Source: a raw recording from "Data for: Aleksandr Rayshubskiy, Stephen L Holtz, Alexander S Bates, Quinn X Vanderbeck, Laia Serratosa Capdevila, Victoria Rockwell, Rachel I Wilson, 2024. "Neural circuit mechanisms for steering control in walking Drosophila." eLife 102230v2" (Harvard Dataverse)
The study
The authors examine neural circuits for steering in walking Drosophila. This part of the deposit is two-photon imaging of the central complex: 177 trials of 60.5 s from four experimental and four control flies.

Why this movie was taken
It is one trial of many, experimental fly 19, trial 16, not chosen for its content. From file labels (inferred), E-PG compass neurons express GCaMP6f and P-EN1 neurons the ATP-gated channel P2X2; controls lack the P-EN1 driver. Brief pulses at 4.5, 18.6, 32.3 and 45.2 s are inferred to be pump puffs, presumably ATP; substance, dose and site are unrecorded. Top: green is channel 1 (inferred GCaMP6f), magenta the red detector, source unknown. Bottom: green dF/F of the same field, black-red-yellow-white for 0 to 2.1, relative to each pixel's 20th percentile. 250 frames, 0.2420 s each; each is the mean of 3 volumes of 16 planes (nominal step 5 um), so depths overlap. Smoothed, no motion correction: brain movement can change dF/F. The neuropil is not named (possibly the ellipsoid body seen obliquely) and may leave the field. Orientation and scale are unknown; walking is not shown.

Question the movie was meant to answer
Where is the green signal over the minute, and does its position or strength change, around the puffs or at other times?

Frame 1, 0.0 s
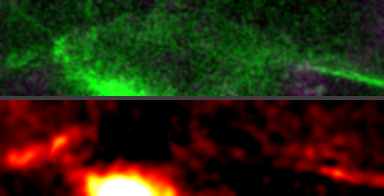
E-PG compass neurons each fill one wedge of the ellipsoid body, a ring in the fly's central complex, and carry its heading signal to the protocerebral bridge and gall. In other work, recurrent excitation and broad inhibition confine their activity to a single "bump" that moves around the ring as the fly turns. P-EN neurons receive E-PG input in the bridge and project back to the ring with an angular offset, so unequal left and right P-EN activity pushes the bump round. Here P-EN1 cells are inferred to carry P2X2, which fly neurons otherwise lack, so an ATP puff should depolarise them and, through them, relocate the E-PG bump without a real turn.

Before any puff, E-PG calcium is already concentrated in one sector at the edge of the imaged tissue, where GCaMP dF/F exceeds the top of its scale, while most of the remaining arc is near baseline. That is what a single heading bump would look like if this neuropil is the ellipsoid body, though the sector is cut off and its true peak may lie outside the field. Smaller rises occur in tissue beside it and along a thin process at the far side, probably an E-PG neurite bundle, though brain movement could also raise dF/F along so narrow a structure.

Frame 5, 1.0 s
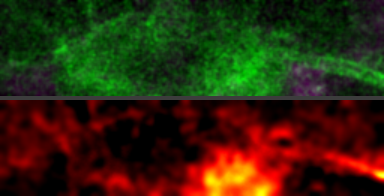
The E-PG bump changes place on its own, more than three seconds before the first puff. GCaMP dF/F in the original sector weakens over about half a second, extends a little farther along the arc by 0.7 s, then falls close to baseline within one frame as a sector across the ring rises to a high but lower peak. This one-for-one exchange fits a network in which shared inhibition lets only one group of wedges dominate.

A fast turn, with P-EN input pushing the bump round, could cause it, but walking is not shown. The arc linking the two sectors within view stays near baseline, so the bump either jumped or probably passed through the part of the ring outside the field. The neurite bundle beside the new sector also shifts and looks double, so brain movement probably contributes, though a small shift would not easily swap activity between opposite sides.

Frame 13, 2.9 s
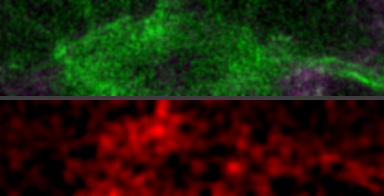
The E-PG bump settles in its new sector only briefly, then largely disappears from view, still before any puff. Those wedges were still charging at 1.0 s: GCaMP dF/F reaches the top of its scale at 1.2 s, so my earlier "lower peak" described only the rise. It then fades over about a second. Calcium clearance and indicator decay probably set part of that pace, so firing may have moved or dropped sooner.

By 2.2 s the remnant hugs the cut edge, with weak signal along it toward the bump's first side, where a faint rise remains at 2.7 s. This favours travel through the unseen part of the ring. By 2.9 s only a weak, broad rise occupies the arc opposite that edge, near flicker level. The bump may lie outside the field, or its amplitude may have fallen, as E-PG activity can when flies stop walking.

The neurite bundle brightens and fades with its neighbouring sector, as expected if it carries those cells' processes, though it also shifts.

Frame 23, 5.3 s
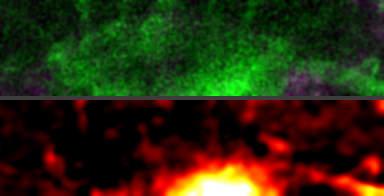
The E-PG bump first rebuilds, then relocates just as the puff arrives. At 3.2 s it is already strong in the arc opposite the cut edge, with the brain steady, so the weak rise at 2.9 s was probably its beginning. It weakens and spreads toward the first side by 3.9 s, then resharpens, and at 4.4 s those wedges saturate GCaMP dF/F. A rise across the ring, on the neurite-bundle side, first appears at 4.6 s, just after the puff, while the old bump is still strong. At 4.9 s the old wedges are nearly silent and the new sector is near the top of the scale; by 5.3 s it saturates at the cut edge.

The timing fits ATP opening P2X2 on P-EN1 cells, whose output excites new E-PG wedges while shared inhibition silences the old. A new bump growing as the old one dies, with little signal between them, looks more like a jump than a rotation. The exchange near 1 s was similarly abrupt without a puff, however, so a spontaneous turn or puff-evoked walking could also explain it.

The bundle is bright in raw GCaMP at 4.4 s while its neighbouring sector is quiet, so it probably carries processes of opposite-arc cells too. The brain shifts clearly at 3.4–3.6 and 5.1 s, making dF/F less reliable then.

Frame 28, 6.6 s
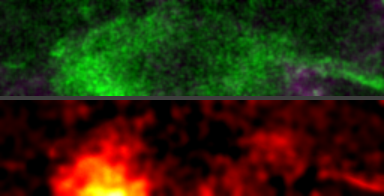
The E-PG bump holds its post-puff position for about a second, then switches to the other side of the ring, the side it occupied at the start. GCaMP dF/F stays saturated in the neurite-bundle-side wedges until 6.1 s, spreading slightly away from the cut edge. At 6.3 s those wedges weaken while a faint rise appears across the ring, and by 6.6 s activity there is strong and the old sector only weak. The brief overlap may partly be indicator decay and frame averaging.

The weak signal at 6.3 s lies along the cut edge and the opposite arc stays quiet, so travel through the unseen ring is again likely. In other work, walking flies whose visual surroundings are rotated turn back toward their goal (PMC10881397), and a puff-shifted bump might provoke a similar compensatory turn. Here the bump has not regained its pre-puff arc, so continued rotation or a spontaneous turn is equally possible.

A small spot on the ring's rim and a loop beside the bundle brighten and fade with the bundle-side bump, in raw GCaMP and while the tissue is steady from 5.6 s. They are probably neurites of the active E-PG cells.

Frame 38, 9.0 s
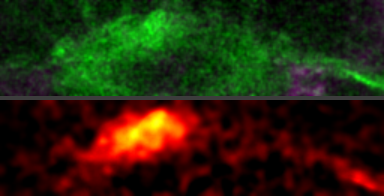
The E-PG bump advances from the wedges beside the cut edge into the arc opposite it, this time through ring tissue that is in view. By 7.0 s GCaMP dF/F is near the top of its scale in a band linking the two places. The band contracts toward the first side by 7.8 s, at somewhat over half of that scale, and fades only gradually, to a weak, broad rise at 8.7 s. One frame later, at 9.0 s, the opposite arc is strongly active while the cut-edge wedges are nearly quiet. The neurite bundle also shifts and brightens at 7.0–7.3 s, so brain movement probably exaggerates that peak, though raw GCaMP brightens there too.

The slow fade, with the bump still on the first side, would fit slower turning or a pause, since E-PG amplitude rises with turning speed in other work (PMC5440168). If the unseen crossing was continuous, the bump has circled in one direction since the puff and is now in or near its pre-puff arc. That fits a return by compensatory turning better than at 6.6 s, but spontaneous rotation could also bring it here.

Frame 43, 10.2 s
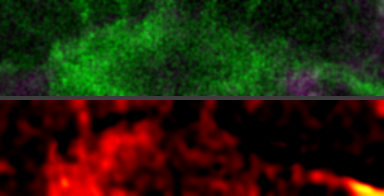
The E-PG bump does not stay in the arc opposite the cut edge. It peaks there at 9.2 s, where GCaMP dF/F reaches the top of its scale, then weakens and spreads back toward the first-side wedges it had just left. By 9.7 s both places are moderately active, and by 10.0 s the strongest ring signal lies beside the cut edge, with a broader, weaker rise at 10.2 s. This gradual drift through adjoining wedges is what a turn in the opposite direction should produce, as the left-right P-EN imbalance reverses. The broad remnant could be indicator decay behind the moving bump, or a bump losing amplitude.

The reversal begins while the neurite bundle is fairly steady, so it is probably neural. From 10.0 s the brain shifts: the bundle moves and blurs, and its dF/F surges without brighter raw GCaMP, so later strengths are less reliable. The brief stay weakens my case at 9.0 s for a compensatory return to the pre-puff heading, and spontaneous turning now seems at least as likely.

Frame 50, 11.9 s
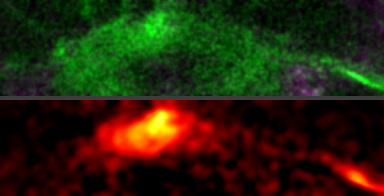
The E-PG bump weakens, fades from view only briefly, then re-forms strongly in the arc opposite the cut edge, with no puff near. The broad activity of 10.2 s seems to weaken through 10.7 s, but the brain is displaced then. Once it settles, at 10.9 s, a modest bump still occupies the first-side wedges. Only at 11.2 s is the ring nearly quiet, with faint rises on the two sides beside the cut edge. The bump had therefore either lost amplitude for a moment, as in a pause, or slipped partly into the unseen ring.

Recovery is fast: a modest rise in the opposite arc at 11.4 s becomes, by 11.7 s, a band near the top of the GCaMP dF/F scale, reaching partway toward the first side. By 11.9 s that tail has shortened. Recurrent excitation and shared inhibition could sharpen a weak bump this way, perhaps as a turn begins. Raw GCaMP brightens too while the ring stays fairly steady, so this is probably neural.

The bump is again near its pre-puff arc, so the 10.2 s departure counts less against a compensatory return than I suggested, though spontaneous turning remains possible.

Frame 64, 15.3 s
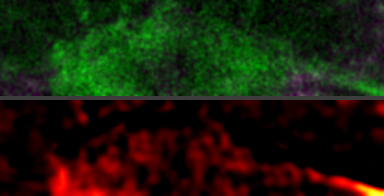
The E-PG bump holds its place in the arc opposite the cut edge for about two and a half seconds, then collapses there and begins to reappear elsewhere. From 12.1 to 14.1 s its GCaMP dF/F rises and falls, recovering at 12.9 s to nearly the 11.9 s peak and again, less, at 13.6 s, while its position barely changes. Recurrent excitation can hold a bump this way when left and right P-EN drive is balanced, so the fly was probably standing or walking fairly straight.

By 14.8 s only weak, diffuse activity remains, and by 15.3 s a moderate rise lies in the first-side wedges against the cut edge, where raw GCaMP also brightens. No strong band links the two places, so the bump may have weakened before re-forming, crossed between the sampled moments, or moved partly out of view. With no puff near, a spontaneous turn is the likely cause. The bundle's dF/F surges at 13.1 and 15.3 s without matching raw brightening, so those are probably movement.

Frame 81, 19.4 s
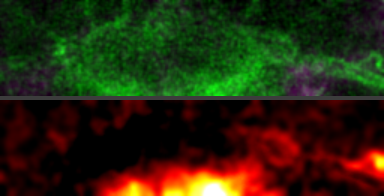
The E-PG bump stays modest and unsettled until the second puff, then strong activity appears along the cut edge. From the first-side wedges it swaps to the bundle-side wedges at 16.0–16.3 s and back by 16.5 s, probably through the unseen ring. By 18.0 s only weak activity remains. The bump then re-forms in the opposite arc at 18.2 s and, by 18.5 s, in a clearer band centred on the first side, so that is where the puff at 18.6 s finds it.

At 18.7 s the first-side activity is weak and broad. By 19.0 s the bundle-side wedges are near the top of the GCaMP dF/F scale and the first side is nearly silent, an abrupt exchange like the one after the first puff. P-EN1 drive through P2X2 could excite these wedges as shared inhibition silences the rest. By 19.4 s bundle-side dF/F saturates and a second peak has appeared toward the first side, also along the cut edge, so the bump is probably centred in the hidden ring and seen at both its ends.

Raw GCaMP brightens there too, and the loop beside the bundle lights up again. The ring has almost no sideways shift by 19.4 s, so the loop is probably E-PG neurites rather than displaced tissue, though a change in depth cannot be excluded.

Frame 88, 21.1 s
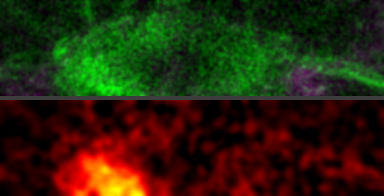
The E-PG bump gathers into the bundle-side wedges, holds there briefly, then crosses to the first side. Through 19.9 s activity remains a shallow, two-peaked band along the cut edge, strong at both ends, as expected if the bump is centred in the hidden ring between them. By 20.2–20.4 s one compact bump saturates GCaMP dF/F in the bundle-side wedges and reaches well away from the edge, with clear raw brightening in steady tissue, so this peak is probably neural. The bump has probably moved out of the hidden ring rather than simply grown.

The bump weakens by 20.7 s. At 20.9 s both sides are modestly active, and by 21.1 s the first side dominates while the old wedges approach baseline. The opposite arc stays weak, again suggesting passage through the hidden ring.

After the first puff, too, the bump saturated the bundle side, then switched to the first side about two seconds after onset. That repetition strengthens a puff-linked effect, followed perhaps by compensatory turning, but similar swaps occurred without puffs.

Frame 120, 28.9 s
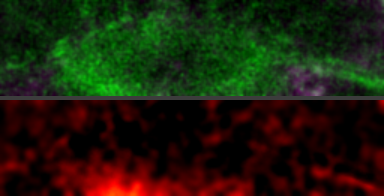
The E-PG bump now stays in the first-side half of the ring, drifting to and fro between the cut edge and the opposite arc rather than circling. GCaMP dF/F falls from its 21.1 s peak to a weak remnant by 22.4 s, then recovers from 22.8 s. At 24.1 s a band at about two-thirds scale fills the adjoining wedges of both places, and by 25.0 s activity is strongest in the opposite arc; raw GCaMP brightens at both times. By 26.0 s the bump is back on the first side. It then thins along the cut edge by 27.5 s, returns in strength to the first-side wedges at 27.9 s, and withdraws to the edge again. Small opposing turns, with P-EN imbalance reversing between them, would explain this; the weak spells suggest slow movement or pauses.

By 28.9 s the signal hugs the cut edge, with a weak tail toward the bundle side, so the bump is probably entering the hidden ring. The tissue is steady then, which favours real travel over exposed hidden tissue.

The bump was on this side just before the second puff, so its stay could reflect a compensatory return, though its wandering makes that tentative. The bundle's surge at 23.6–23.8 s, as the whole ring shifts, is probably mostly movement.

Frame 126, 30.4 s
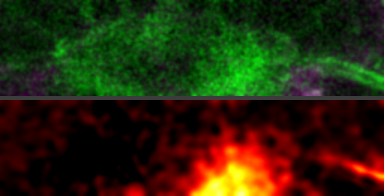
The E-PG bump crosses from the first side to the bundle-side wedges with no puff near, as the signal along the cut edge at 28.9 s suggested it might. It first spreads slightly back into the first side at 29.2 s. By 29.4 s both sides are only weakly active, and one frame later bundle-side GCaMP dF/F is near the top of its scale while the first side is almost quiet. The opposite arc stays quiet, so passage through the hidden ring is likely, with P-EN input during a fast spontaneous turn the probable drive.

The bump is not yet anchored. It weakens through 30.1 s, when a small first-side rise reappears at the cut edge, then strengthens and reaches farther from that edge by 30.4 s. It may have slipped partly back into the hidden ring and returned, or briefly lost amplitude.

Raw GCaMP follows these changes, so they are probably neural despite bundle shifts. Such a strong bundle-side peak without a puff weakens my puff-linked reading at 21.1 s.

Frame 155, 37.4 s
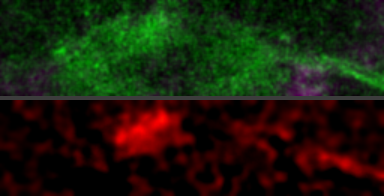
The E-PG bump leaves the bundle side before the third puff and is thrown back there just after it. From 30.9 s it weakens and spreads through visible ring tissue, and by 32.1–32.3 s, as the puff arrives, a modest bump lies in the opposite arc and the wedges next to it. At 32.6 s that bump is still there, at half-scale, while a second, brighter one grows at the bundle-side cut edge. By 32.8 s, half a second after onset, the new one saturates GCaMP dF/F and the old is gone. Such an exchange, with two bumps briefly competing, fits P2X2-driven P-EN1 input exciting a fixed group of wedges better than a turn carrying one bump along. All three puffs have now been followed by saturation there.

The bump hugs the edge and dips by 34.5 s, then at 34.7–35.0 s is stronger and farther into view, with clear raw brightening in steady tissue. The loop beside the bundle brightens with the first peak, probably as E-PG neurites. This bump holds the bundle side for over three seconds, so the two-second switch noted at 21.1 s is not a fixed response.

By 36.2 s activity is weak and broad, and by 37.4 s a modest bump occupies the opposite arc, close to where the puff found it. That suggests rotation through adjoining wedges, perhaps a compensatory or spontaneous turn, at lower amplitude.

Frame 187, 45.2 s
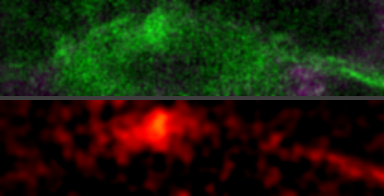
The E-PG bump stays on the first-side half of the visible ring, drifting between the cut-edge wedges and the opposite arc, mostly at low amplitude. From the opposite arc its GCaMP dF/F fades to a weak, broad rise by 38.6 s, then re-forms as a compact, half-scale bump in the first-side wedges at 39.1–39.6 s. It returns through adjoining tissue from 40.6 s and peaks in the opposite arc at 42.0 s, again somewhat over half-scale. It then broadens into a band joining both places by 42.5 s and shrinks back to a weak first-side rise by 44.0 s. Small opposing turns or slow walking, with weak, alternating P-EN imbalance, would fit; the broad band may be a poorly sharpened bump or one blurred by averaging.

By 45.2 s the bump is compact and stronger in the opposite arc, where raw GCaMP also brightens. This coincides with the fourth puff's onset, so it is probably the starting position rather than a response: earlier puffs were followed by bundle-side saturation, and the first and third also found the bump in or beside this arc.

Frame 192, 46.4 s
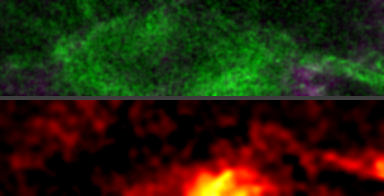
The E-PG bump sweeps roughly halfway round the ring within 1.2 s of the fourth puff's onset. From the opposite arc it weakens and spreads toward the first side at 45.4 s, fills those wedges by 45.7 s, and saturates GCaMP dF/F at their cut edge by 45.9 s. At 46.2 s a band runs along that edge, and by 46.4 s a compact bump is at about four-fifths scale on the bundle side, with the old wedges nearly quiet. Raw GCaMP follows each step while the ring stays fairly steady, so this is probably neural. The bundle and the loop beside it brighten late, as after the other puffs, probably as neurites of the active cells.

All four puffs have now been followed by strong bundle-side activity. A repeated destination fits P-EN1 cells at a fixed puff site exciting the same E-PG wedges. This response is slower and weaker than the others, though, and its passage through adjoining wedges, rather than an abrupt exchange, also fits puff-evoked or spontaneous turning. The band along the cut edge strengthens the case that some earlier side-to-side swaps crossed the hidden ring.

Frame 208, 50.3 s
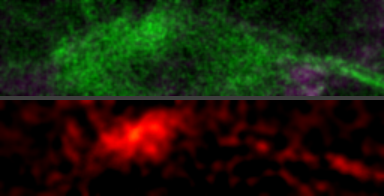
The E-PG bump leaves its post-puff position quickly and ends up back in the arc it held when the fourth puff began. Bundle-side GCaMP dF/F falls from near saturation at 46.4 s to a faint remnant at 47.1 s, when weak activity is scattered over both halves of the ring. By 47.6 s a modest, broad rise favours the opposite arc. No strong band joins the two places, so the route is unclear and the bump may have weakened before re-forming.

It then drifts to the first side by 48.4 s and stays low and diffuse through 49.6 s, as in slow walking or a pause. By 50.3 s it is compact and about half-scale in the opposite arc, where raw GCaMP also brightens, so recurrent excitation and inhibition have probably resharpened it.

This return fits P-EN1 drive ending and a compensatory turn restoring the heading. But the bump has often occupied this half without puffs, so spontaneous turning remains possible.

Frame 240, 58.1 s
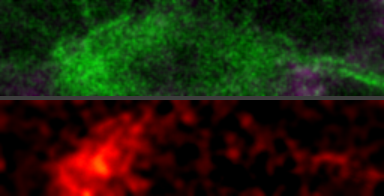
The E-PG bump leaves the opposite arc, nearly fades out on the first side, then rebuilds and swings through the opposite arc and back, with no puff since 45.2 s. By 51.5 s only weak, diffuse GCaMP dF/F remains in the first-side wedges, and by 53.0 s it is a faint trace near the cut edge. This fits a pause with little drive to the ring, though part of the bump may lie in the hidden tissue.

From a modest first-side rise at 53.7–53.9 s, activity becomes a band through adjoining wedges by 55.4 s, then sharpens in the opposite arc by 56.6–57.1 s. By 57.6 s it has swung back, and at 58.1 s it is about half-scale on the first side, with a tail toward the arc it left. Raw GCaMP follows, so the swing is probably neural, and small opposing turns would explain it. The bundle's surge at 54.2 s accompanies a shift, so is probably movement.

Repeated visits to this half fit a fly wavering around a preferred heading, but make the 50.3 s return weak evidence for puff compensation.

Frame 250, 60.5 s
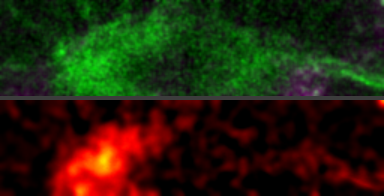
The E-PG bump ends the trial still swinging through the first-side half of the ring, 13 to 15 s after the last puff. First-side GCaMP dF/F drops to a weak remnant by 58.6 s, and one frame later a compact bump near three-quarter scale fills the opposite arc. By 59.3 s activity bands back toward the first side, and by 59.8–60.0 s it hugs the cut edge, probably partly in the hidden ring. By 60.5 s it is strong farther into view, with a tail toward the opposite arc. Alternating left-right P-EN imbalance during small, quick turns would explain this. Raw GCaMP brightens at each place, so the swing is probably neural; the bundle's 59.3 s surge, as it shifts and blurs, is probably movement.

Over the minute, all four puffs were followed within about a second by strong bundle-side activity, consistent with P2X2-driven P-EN1 input. Unprompted visits there were few, so four of four is unlikely to be coincidence. Without walking data, however, this trial cannot tell a direct push on the bump from a turn the puff provoked.

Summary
E-PG neurons tile the ellipsoid body, probably the ring seen here. In other work, recurrent excitation and shared inhibition sustain one heading bump, which P-EN input rotates. Here E-PG calcium usually occupied one sector at a time. The bump swapped sides at 1.0 s before any puff, faded by 2.9 s, then rebuilt in the arc opposite the cut edge. After the 4.5 s puff it saturated the bundle side (5.3–6.1 s), switched to the first side, and reached the opposite arc by 9.0 s. It reached the bundle side again after the other puffs (from about 19.0, 32.6 and 46.4 s), as P2X2-driven P-EN1 cells could cause. Two of these moves (4.6–4.9 and 32.6–32.8 s) were exchanges in which the new bump grew while the old one was still visible; the fourth was a sweep along the cut edge. Between these visits it drifted through adjoining wedges, paused, faded and re-formed, and from 37 s it mostly kept to the first-side half apart from the fourth puff's excursion. Opposing turns would explain the swings, but walking is not shown. Part of the ring was hidden throughout.

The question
Largely answered. GCaMP signal forms a localised patch on the ring that changes both place and strength throughout the minute. It lies on the first side at 0.0 s, in the opposite arc at 9.0 s, along the cut edge at 19.4 s, in the opposite arc at 45.2 s and on the first side at 60.5 s. Each puff found it in the first-side or opposite-arc part of the ring, and strong bundle-side signal began about 0.3 s after the first three puffs and 1 s after the fourth. Similar signal appeared without puffs (1.0–1.9 and 29.6–30.9 s, and more weakly at 16.0–16.3 s), but too rarely to make four of four likely by chance. In two other trials of this fly all nine puffs were also followed by bundle-side signal, whereas sixteen puffs in two control-fly trials gave no consistent response, though one control's view changed partway. The effect is therefore probably puff-linked and driver-dependent; whether P-EN1 cells push the bump directly or through a turn is not shown. Raw brightening in steady tissue makes the main changes probably neural. The hidden ring, brain movement (about 3.4, 5.1, 7.3, 10–10.7, 13.1, 23.6 and 59.3 s) and clipped dF/F limit measures of position and amplitude.

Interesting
1. The bump reached the bundle side after every puff, from starting places spread between the first side and the opposite arc and by different routes. A fixed group of ATP-activated P-EN1 cells could set the destination, rather than a fixed rotation. Confidence is moderate to high that the landing is puff-linked, since it recurs in the fly's other trials, and low to moderate for this mechanism. Move the puff site, image the whole ring, and track walking to exclude puff-evoked turns.

2. The bump sometimes faded almost completely, then re-formed within about half a second (2.9–3.2 and 11.2–11.7 s), sometimes elsewhere. Heading activity may lose amplitude during pauses and be resharpened by recurrence. Confidence is moderate for fading in view but low for true loss, since it may have hidden. Whole-ring imaging with tracked walking would separate these.

3. From 37 s the bump mostly wavered within one half of the ring, returning there after the fourth puff by about 47.6–50.3 s. This could reflect a preferred heading restored by compensatory turning. Confidence is low. Test whether tracked turns reverse each puff-evoked shift, and whether the return disappears when the fly cannot turn.

